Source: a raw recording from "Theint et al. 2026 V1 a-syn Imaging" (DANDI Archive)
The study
Lewy body dementias involve alpha-synuclein aggregates in cortical neurons and impaired visual perception. The authors injected primary visual cortex (V1) of Thy1-jRGECO1a mice with alpha-synuclein pre-formed fibrils, which seed aggregates, or a control solution, and imaged awake mice over the following months to ask how this affects spontaneous and visually evoked activity.

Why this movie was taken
It is one of many recordings, not chosen for what it shows. Awake, head-fixed mouse, upper layers of V1, 5 months after injection; the file does not say which injection. jRGECO1a brightens when neurons and their processes fire; it does not report aggregates. Left: fluorescence. Right: rise above each pixel's 30th percentile in this clip, black 0% to white +67%, smoothed; faint flickering grain is photon noise. By protocol, gratings in one of 8 directions drifted for 1 s, with 3 s of gray between, shown to the opposite eye; onsets and directions are not in the file. Excerpt of 59.6 s, 150 frames, about 0.4 s apart, each averaging 4 raw frames (10 Hz). Pixels are 1.1 µm. Frames were aligned sideways; motion in depth and bleaching are uncorrected.

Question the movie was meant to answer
Which neurons or processes, if any, change in brightness during grating presentation, when, where and how strongly?

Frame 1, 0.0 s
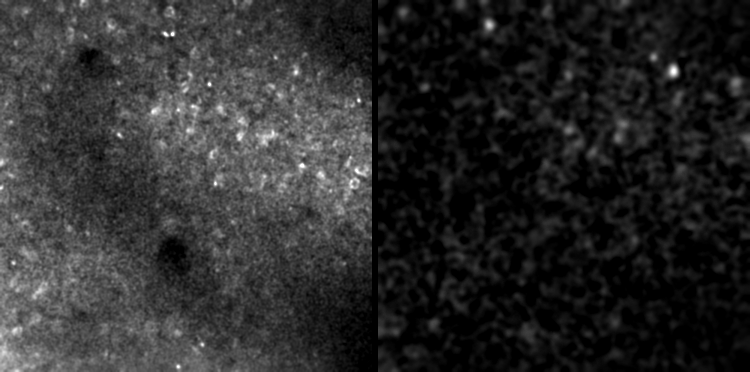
Layer 2/3 of visual cortex is a mesh of excitatory neurons whose dendrites and axons fill the neuropil between their cell bodies. The Thy1 promoter drives jRGECO1a in a subset of them. When a neuron fires, calcium enters through voltage-gated channels and the sensor brightens within tens of milliseconds, then fades over several hundred, so a short burst should span one to a few of these frames. In healthy mouse V1, a drifting grating drives sparse groups of neurons tuned to its direction, relayed from the eye through the thalamus. The experiment asks whether seeded alpha-synuclein changes that drive; which injection this mouse received is unknown.

Labelled tissue is brightest in one broad patch, where small rings mark cell bodies whose nuclei exclude the sensor. The dim band and its round dark gaps are probably blood vessels or their shadows. Steadily bright specks may be processes seen end-on or sensor stored in lysosomes, as reported for jRGECO1a, so resting brightness is not activity.

The network is mostly quiet now: two compact sites, about soma-sized or smaller, stand clearly above baseline, with weaker ones around the labelled patch. The close-up region shows little beyond noise. Whether these sites are spontaneous or grating-driven cannot be told from one frame.

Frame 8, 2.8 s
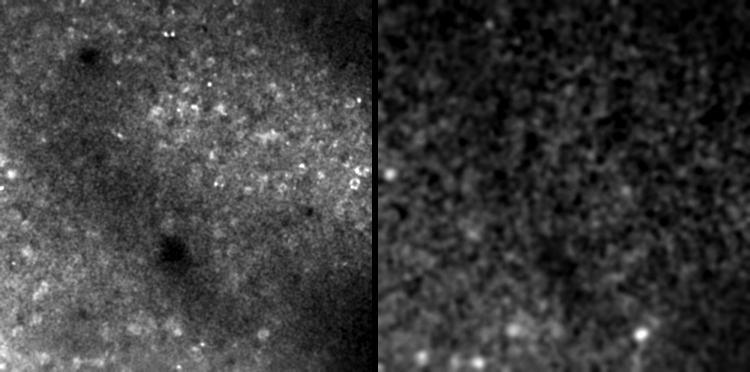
Activity has shifted from scattered single cells to a broader rise in one part of the network. Of the two sites active at the start, the stronger fades within about a second, while the other flares again at 1.2 s together with a pair of cells in the bright patch, so it probably fires in repeated short bursts. A different soma-sized site, beyond the vessel from the bright patch, is raised from 0.8 to 2.0 s, probably one neuron firing repeatedly.

From 2.4 s, neuropil on that side brightens diffusely, by about 15%, and stays raised, while the bright patch changes only a few percent. By 2.8 s about five compact sites, most likely cell bodies, stand out there; some were already rising at 2.4 s, but the one at the tissue's edge appears only now. Shared synaptic input probably activates many dendrites and axons while only a few cells fire strongly.

A grating or a change in arousal could supply that input. Movement in depth is a weaker explanation: resting cell outlines in the bright patch are about as distinct as in quiet frames, and one side of the field rises far more than the other.

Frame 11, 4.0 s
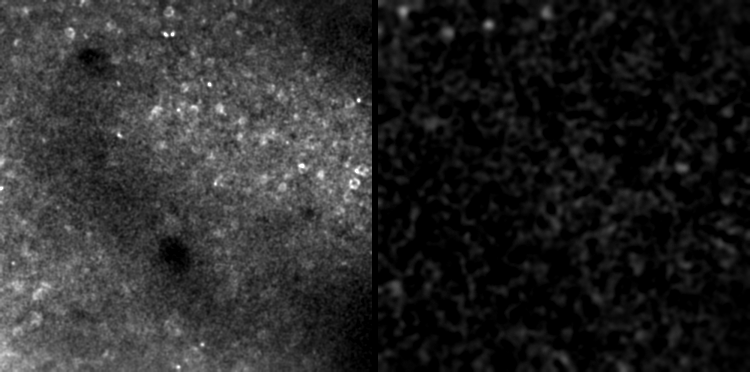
The shared rise in neuropil activity ends here, and the network falls back toward its resting level. Dendrites and axons beyond the vessel stay diffusely raised through 3.2 s, drop sharply by 3.6 s and are near baseline at 4.0 s. The neuropil was therefore up for roughly a second, which would fit a 1 s grating, but a brief arousal change could last as long.

The cells do not all stop together. The neuron at the tissue's edge stays strong at 3.2 s and is gone by 3.6 s, while another in this group fades stepwise until 4.0 s, probably as calcium is cleared and the sensor releases it. As this group fades, several soma-sized sites rise at the opposite end of the field by 3.6 s, and some persist at 4.0 s without a diffuse rise.

These could be differently tuned or spontaneously active neurons. However, a nucleus-sparing ring becomes clear there while cell outlines fade at the other end, so a tilt or depth shift could explain part of the exchange.

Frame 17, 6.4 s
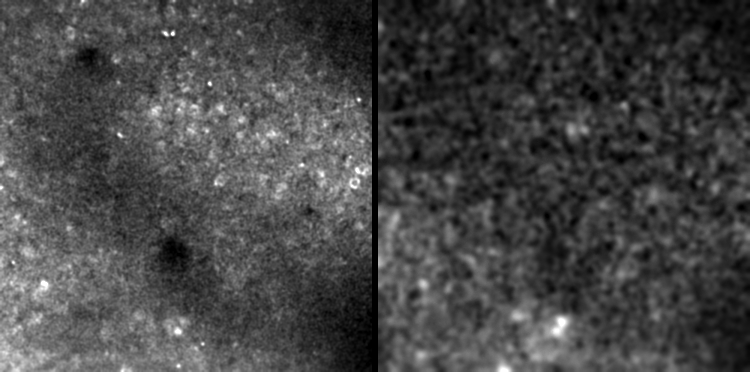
The neuropil beyond the vessel brightens again at 6.4 s, about 4 s after its previous onset at 2.4 s. That interval matches the protocol's cycle of 1 s grating plus 3 s gray, which strengthens the case for visual drive, although two events cannot establish it. Several compact sites, probably cell bodies, rise with the neuropil; the strongest is a close pair near the tissue's edge, while the round vessel gap rises less.

Between these events, activity is sparse and brief. One soma-sized site beyond the vessel flashes at 4.4 s and is gone by 4.8 s. Several cells in the bright patch then rise together at 4.8 s, with only a weak diffuse increase, and mostly fade by 5.2 s. A few different sites appear at 5.6 s. These are probably short spontaneous bursts.

Faint horizontal streaks and altered cell outlines at 6.4 s suggest movement during the scan, so arousal or a depth shift could contribute to the latest rise.

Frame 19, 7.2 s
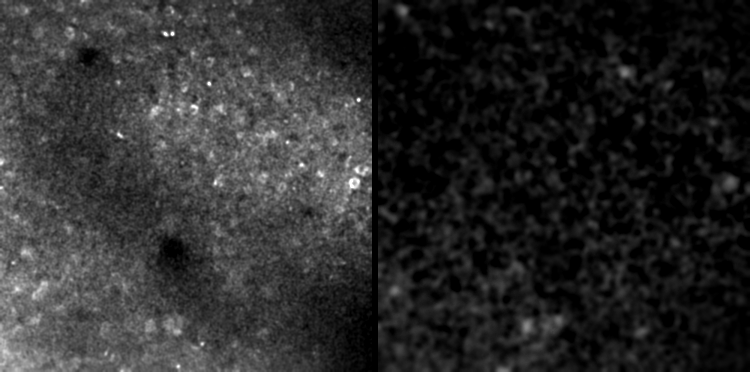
The second shared rise ends faster than the first: dendrites and axons beyond the vessel are clearly less active at 6.8 s, and by 7.2 s the neuropil across the field is near baseline. It was raised for only two frames, against three in the first event, so the match to a 1 s grating is looser. The fall also reaches the bright patch, so an input shared across the field, such as arousal, or recovery from movement remains possible.

The strongest cells outlast the neuropil, as they did before. The close pair is still strongly raised at 6.8 s, then only weakly at 7.2 s, probably because a burst loads these cell bodies with more calcium to clear. The pair spreads into a ring-like cluster as it fades, so it may be parts of several neighbouring neurons. Nearby cells also change outline, and a nucleus-sparing ring across the field fills in with only a weak rise, so a depth shift probably contributes.

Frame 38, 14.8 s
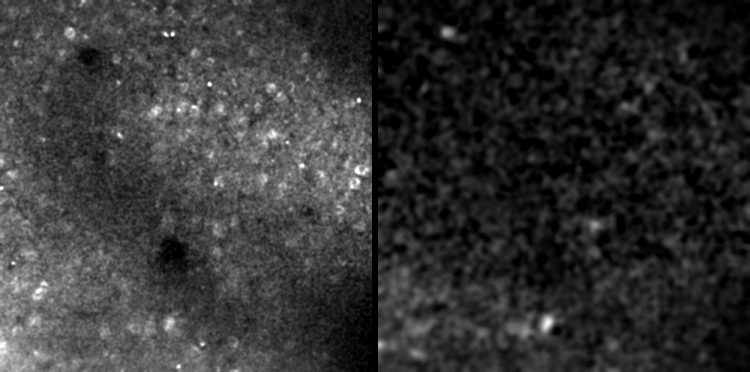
The neuropil beyond the vessel keeps rising on a 4 s beat, at 10.4 s and again from 14.4 s. With 2.4 and 6.4 s that makes four in a row, so the gratings are now its likeliest driver, although an arousal change locked to each grating would look the same. At 10.4 s it reaches about 14% above its usual level and fades over the next two frames. One neuron at the tissue's edge sits at the top of the scale from 10.0 to 10.8 s, starting just before this rise. At 14.8 s the rise is near 10%, strongest toward the tissue's edge, and its strongest site lies in the cluster active during the second event, so the same cells may share this input.

From 8.0 to 9.2 s the whole field drops below baseline, by up to 18% beyond the vessel and about 13% in the bright patch. Cell outlines keep their pattern, and a few patch cells still rise at 8.4 s, so defocus explains it poorly. Neuropil activity may be suppressed after the grating, or blood may absorb more light.

Cells also fire off the beat. A neuron beside the round vessel gap reaches the top of the scale at 12.0 and 12.4 s, fades at 12.8 s, flares again at 13.2 s and is gone by 13.6 s, probably two spontaneous bursts.

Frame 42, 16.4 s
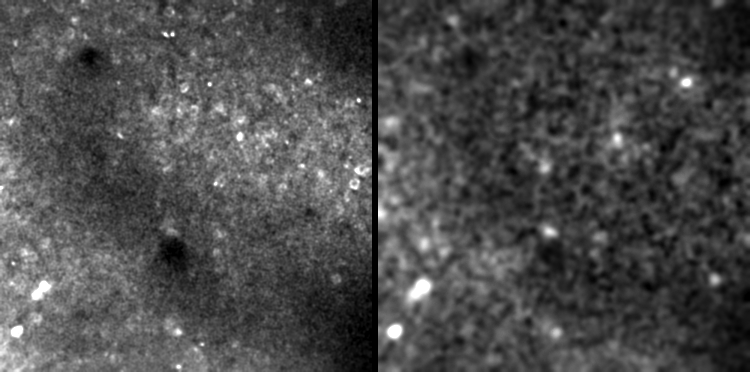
The network now enters its most widespread activation so far, led by a few neurons firing hard beyond the vessel. Two soma-sized sites there are moderately up at 15.6 s and reach the top of the scale at 16.0 s. By 16.4 s a cell touching one of them joins, and more cells rise beside the round vessel gap and in the bright patch. The neuropil begins to brighten at 15.6 s and spreads across much of the field, more strongly beyond the vessel, by about 20% at 16.4 s, than in the bright patch, so a uniform brightness change is unlikely.

This onset misses the 4 s beat, which predicts 14.4 and 18.4 s. The rise seen at 14.8 s, already up at 14.4 s, has largely faded by 15.2 s, so it lasted about as long as a 1 s grating. The present event starts only after that window, so arousal or spontaneous recurrent excitation is the likelier cause. It shows that the network can activate together without a grating, but does not undo the earlier match. Large, staggered rises in single cells with their outlines in place argue against depth shift as the main cause.

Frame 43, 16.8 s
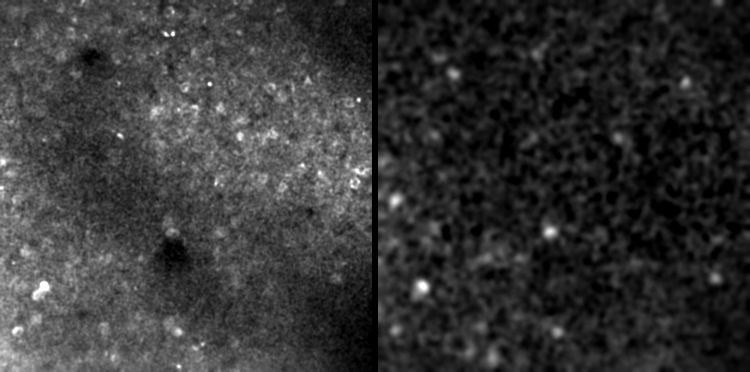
The shared activation roughly halves within one frame: dendrites and axons in the bright patch fall close to baseline, while those beyond the vessel stay moderately raised. The neuropil had been up for three frames, from 15.6 to 16.4 s, so duration alone does not separate a grating from arousal; its timing off the 4 s beat favours the latter or recurrent excitation.

The neurons recover at different rates. Of the touching cells, the one that joined last is now only weakly raised while its partner stays strong. The isolated cell near the corner drops from the top of the scale to a weaker rise, and its filled disc opens into a ring, supporting its identity as a cell body with a sensor-poor nucleus. Shorter firing or faster calcium clearance could explain this.

The neuron beside the vessel gap holds its rise, and two other soma-sized sites stand out as the neuropil falls, one near the tissue's edge and one near the upper vessel gap. Some cells therefore probably fire independently of the shared input.

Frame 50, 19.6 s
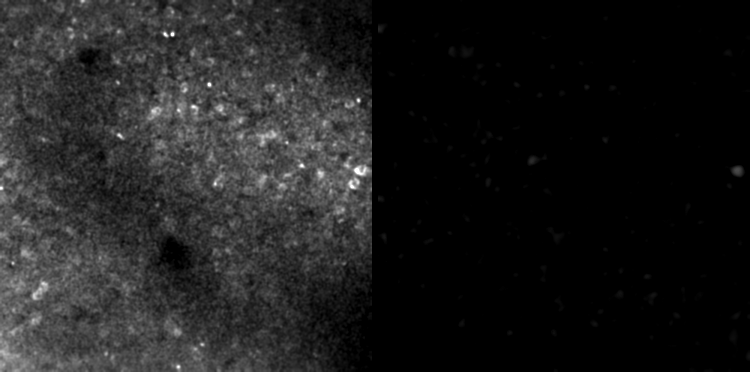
A few neurons fire hard first, then the network beyond the vessel activates more broadly. At 17.6 s one cell toward the lower vessel gap and two in the bright patch reach the top of the scale. Thin processes extend from them, probably dendrites invaded by back-propagating spikes. The patch cells are gone or much weaker by 18.4 s, but the cell toward the gap stays strong until then and fades at 18.8 s, so it probably fires through the start of the shared rise.

At 18.4 s several other soma-sized sites and the surrounding neuropil are raised. The neuropil is up by about 15% at 18.4 and 18.8 s and fades at 19.2 s, while one pair of touching sites fades more slowly. Onset and duration both fit the predicted 18.4 s grating and strengthen the case for visual drive; the patchy firing at 17.6 s looks spontaneous.

At 19.6 s fluorescence dips below baseline across the field, by about 11% beyond the vessel, which empties the map because it shows only rises. Cell outlines stay crisp, so defocus is unlikely. The dip follows soon after the predicted grating ends, as the one at 8.0 s did, and may reflect suppressed neuropil firing or a change in blood absorption.

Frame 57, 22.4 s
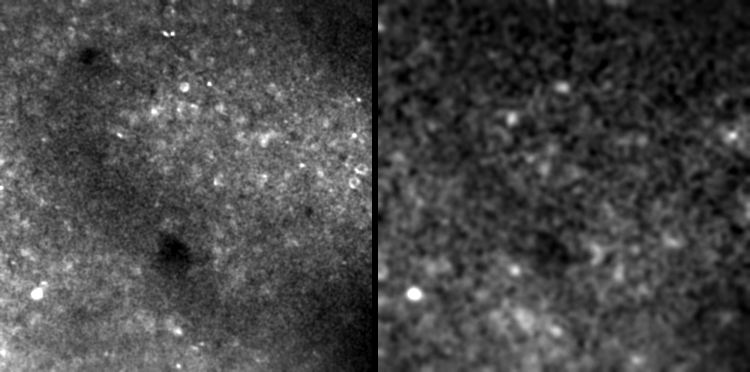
The network beyond the vessel moves from sparse single-cell firing into another shared activation at 22.4 s, exactly when the 4 s beat predicts a grating. It is the sixth predicted onset in a row to bring a rise, so visual drive is now the leading explanation, with the event at 16.0 s as the exception; arousal locked to each grating could still do the same. The neuropil brightens by about 20% beyond the vessel and by roughly half as much in the bright patch, so a uniform brightness change is unlikely.

One neuron near the tissue's edge leads: raised at 21.6 and 22.0 s, it reaches the top of the scale at 22.4 s and fills its ring, probably a burst added to modest earlier firing. A cell in the bright patch also fills and rises.

Before this, a neuron below the lower vessel gap rises from 20.0 s, dips at 20.8 s and is strong again at 21.6 and 22.0 s, probably firing repeatedly without shared drive; at 22.4 s it is still raised but stands out less from the bright neuropil. By 20.0 s fluorescence was back near baseline across the field, so the dip at 19.6 s lasted only about one frame.

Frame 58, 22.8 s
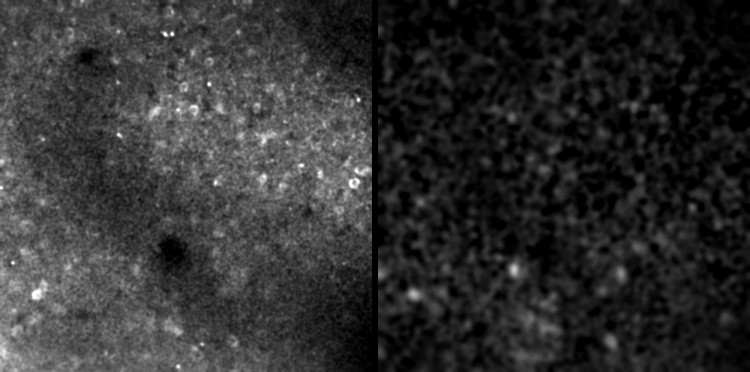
The shared activation is sharply transient: by 22.8 s dendrites and axons across most of the field are near baseline, apart from a weakly raised patch of neuropil beyond the vessel. It stood out for a single frame, shorter than the rises at 2.4 or 18.4 s but on the same beat. An input that drives V1 mainly at grating onset, then adapts, would give such a brief peak; a short arousal change could too. Cell outlines in the bright patch are only slightly clearer than in the previous frame, so refocusing probably contributes little.

The neurons again separate from the neuropil. The strongest cell drops to a moderate rise as its nucleus-sparing ring reopens, which fits calcium clearance after a burst. The site beside the lower vessel gap declines more slowly than the neuropil around it, probably through continued firing or slower clearance. Toward the tissue's edge, another soma-sized site appears as its ring becomes visible, so firing and a small refocusing cannot be separated there.

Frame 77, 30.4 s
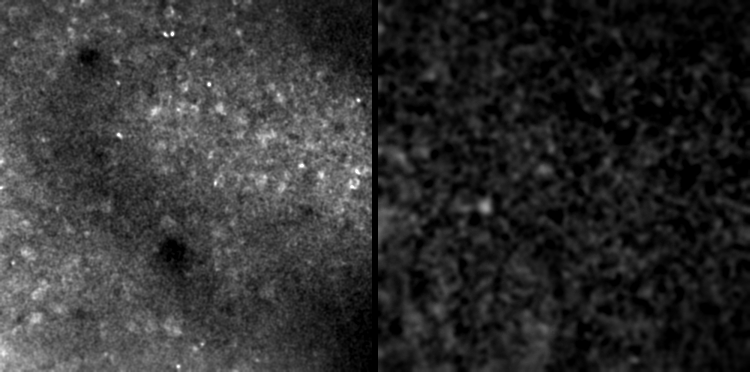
The network alternates between sparse firing by individual neurons and shared rises, at 26.4 s and beginning again now. One neuron beyond the vessel is strong at 24.0 s and weaker at 25.2 s, probably a burst followed by calcium clearance; it is separate from the cell beside the vessel gap seen at 22.8 s. At 24.4 s one of the touching cells flares for about a frame. The neuropil rise at 26.4 s, about 12% beyond the vessel, is broad, half gone by 26.8 s and over by 27.2 s.

By 28.0 s, one neuron at the bright patch's far margin and one in the dark band are strong, then weaken by 29.2 s. Their side gains cells as the opposite side goes dark, so a tilt may contribute, or those cells may simply fire between gratings.

At 30.4 s one compact site accompanies a faint diffuse rise. Both shared rises land on the predicted 4 s beat, and cell outlines are as distinct as usual in this frame, so they add to the case for visual drive.

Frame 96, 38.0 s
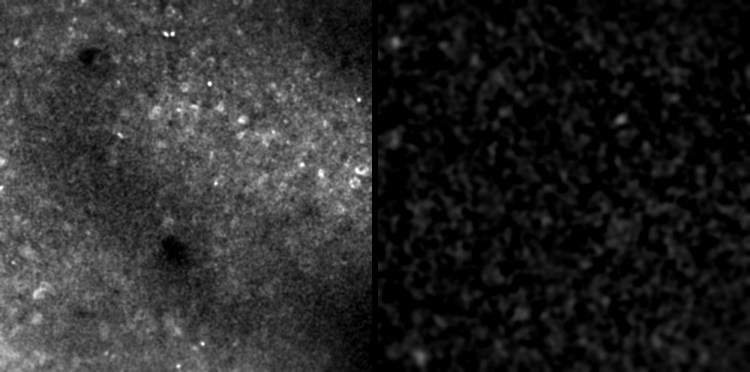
Two shared rises on the 4 s beat frame a stretch of single-cell firing. The first peaks at 30.8 s, about 11% beyond the vessel, with cell outlines smeared by movement. It gives way to a fall below baseline, deepest at 31.6 and 32.0 s, near 19% beyond the vessel. Outlines are crisp again by then, so the fall is not blur; like the dips at 8.0 and 19.6 s it follows the predicted grating, and may be suppressed neuropil firing or a change in blood absorption. One neuron at the bright patch's far edge still rises at 31.6 s, its cytoplasm bright around a dark nucleus, so it probably bursts; by 32.8 s the rise is gone.

The second rise builds from 34.4 s, peaks at 34.8 s near 12% beyond the vessel and fades at 35.2 s, as a 1 s grating would predict. At 35.2 s a cell near the corner and one just below the lower vessel gap are strong.

By 35.6 s the neuropil has fallen, while the corner cell and two sites at the patch's far end are strong. Their separation argues against a single local source, but not against tuned late responses. They fade by 36.8 s, when a site below the lower vessel gap appears. At 38.0 s only a bright-patch cell is clearly, moderately raised.

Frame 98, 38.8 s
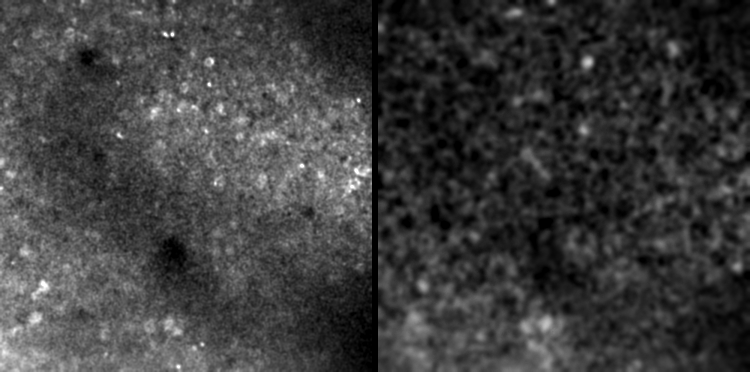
The neuropil beyond the vessel activates again on the 4 s beat, with an onset free of visible blur. At 38.4 s dendrites and axons brighten diffusely toward the tissue's edge by about 12%, while the bright patch changes less and far-edge rings remain crisp. At 38.8 s the rise reaches 16%, somewhat above the one at 34.8 s. This supports visual drive, although arousal locked to the grating could produce the same pattern.

Neurons join progressively: two neighbouring soma-sized sites near the tissue's edge are weakly raised at 38.4 s and stronger at 38.8 s, probably as firing adds calcium. The bright-patch cell raised at 38.0 s has already faded.

At 38.8 s a short, thin process lights up in the dark band, probably a dendrite, and a separate cell appears as a sharp ring at the patch's margin. Far-edge rings now blur and new dark spots appear, so a depth shift may have revealed both.

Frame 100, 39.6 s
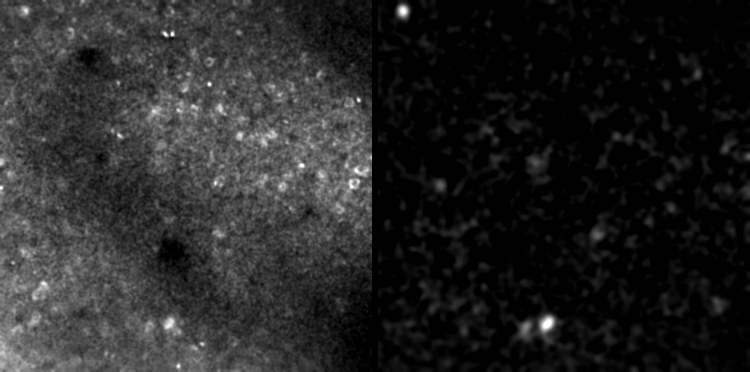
Two neighbouring neurons near the tissue's edge fire hardest just as the shared neuropil activity begins to fall. Both were moderately raised at 38.8 s and reach the top of the scale at 39.2 s, when the neuropil is still up by about 11% around them. The input probably started earlier, with calcium still building in these cell bodies through continued firing. The pair then separates: by 39.6 s one is only weakly raised while its partner, just below the lower vessel gap, stays strong, probably because one stopped firing first. That argues against a depth shift alone.

The neuropil was up for three frames, from 38.4 to 39.2 s, so both its onset and its length of about 1.2 s fit a 1 s grating. By 39.6 s it is back at its usual level. Far-edge rings sharpen at the same time, so a small refocusing may add to the fall.

A neuron in the corner beyond the upper vessel gap flares at 39.6 s, either spontaneously or as a late response. The suspected dendrite at 38.8 s becomes one compact site, then fades, so its identity is uncertain.

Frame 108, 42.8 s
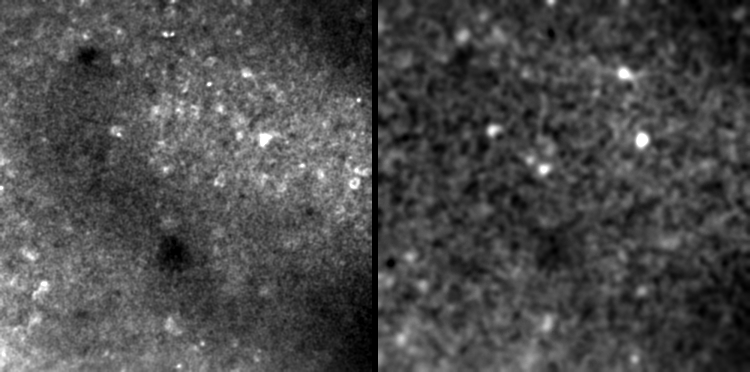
The network goes from near-silence, through a brief burst in a few neurons, to another shared activation. The remaining cell of the pair fades at 40.0 s, while the corner neuron is still strong then and gone by 40.4 s, as calcium clears; neuropil beyond the vessel also sags about 6% below its usual level. At 41.2 s three soma-sized sites rise together at the field's margin across the dark band. Only the strongest persists at 41.6 s, and it is gone by 42.4 s; with little diffuse rise, this looks like spontaneous firing.

The neuropil is up by about 9% at 42.4 s and 18% at 42.8 s beyond the vessel, and now clearly raised across most of the field. A bright-patch neuron is moderately raised at 42.4 s, then reaches the top of the scale with its cell body filled, probably through continued firing. Several separate cells join it. The onset again fits the 4 s beat, supporting visual drive. The rise is unusually widespread, reaching about 15% in the bright patch, so arousal may add to it, and some bright specks dim, so small movement is possible.

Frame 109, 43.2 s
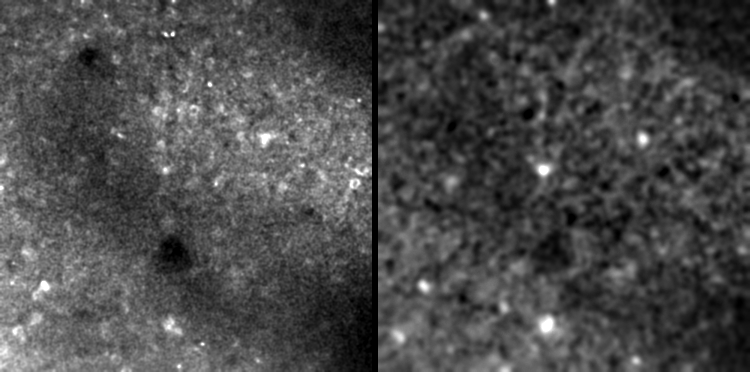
The shared activation peaks in the tissue beyond the vessel, where the neuropil climbs to about 21% above its usual level, while the bright patch only begins to ease. Counting the start at 42.4 s, dendrites and axons there have been up for three frames, as a 1 s grating would predict. The rise beyond the vessel is clearly larger than in the patch or across the dark band, which argues against uniform brightening.

Neurons also trade places. The filled bright-patch cell eases only slightly and stays strong, while two other sites go dark, probably as brief bursts end and calcium clears. The neuron at the patch's border with the dark band holds at the top of the scale, probably by continued firing. Just below the lower vessel gap, a moderately raised neuron now reaches the top; it is the cell that outlasted its partner at 39.6 s. Another toward the field's edge strengthens, perhaps as the input accumulates spikes. Cell outlines match their resting pattern less well than in most frames, so a small movement may exaggerate this exchange.

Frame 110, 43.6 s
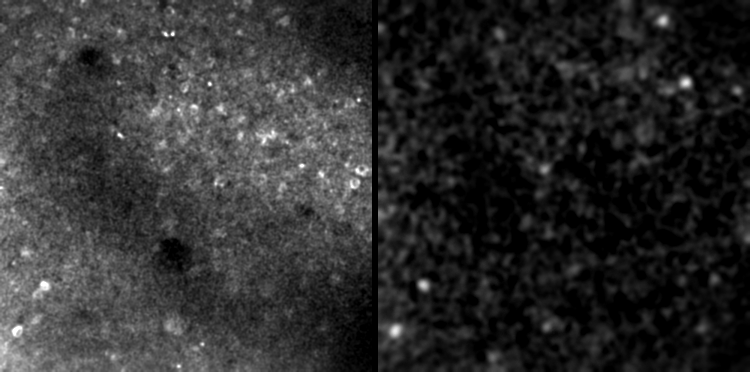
The shared activation ends within one frame: dendrites and axons fall to near baseline, including those beyond the vessel. They were raised for about 1.2 s from the faint start at 42.4 s, so both onset and duration fit a 1 s grating, as the earlier notes predicted. However, the map darkens field-wide and bright-patch rings sharpen, so refocusing probably steepens the fall, and arousal remains possible.

The neurons recover unevenly. The cell below the lower vessel gap and the border cell drop from the top of the scale to weak rises. The former also blurs into a pale disc, so leaving focus may add to calcium clearance. The bright-patch cell fades too, but a neuron toward the tissue's edge stays strong. Its neighbour nearer the corner strengthens, with bright cytoplasm around a darker nucleus, probably from continued firing, though sharper focus may contribute.

Two separate soma-sized sites appear near the bright patch's far margin without a comparable neuropil rise: late responses, spontaneous firing or cells shifting into focus.

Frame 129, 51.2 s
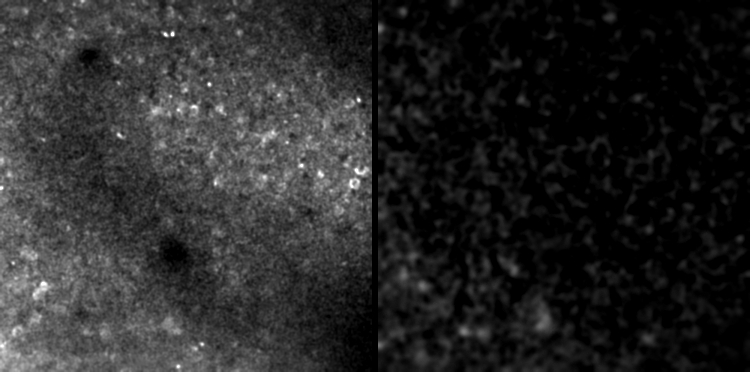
The network returns to sparse firing by single neurons, then answers the beat again at 50.4 s. The two neurons near the tissue's corner are no longer raised by 44.8 s, as expected once firing stops and calcium clears. By then several separate neurons in the bright patch and dark band have risen, and at 45.6 s one of the touching cells beyond the vessel reaches the top of the scale with a patch cell also strong, all off the beat, so probably spontaneous.

The predicted 46.4 s grating brings only about a 5% neuropil rise, the weakest so far, with the neuron just below the lower vessel gap weakly raised at 46.8 and 47.2 s. From 47.6 to 48.4 s the field dips, by up to 16% beyond the vessel, another fall soon after a predicted grating. At 48.8 s, as it recovers, a neuron at the patch's far margin is strong, so it probably fired.

At 50.4 and 50.8 s neuropil beyond the vessel rises about 12% and 9%, fading at 51.2 s. One neuron toward the tissue's edge reaches the top of the scale, and the cell just below the gap is strong in both frames. That cell also rose at 39.2 and 43.2 s, so it is probably visually driven.

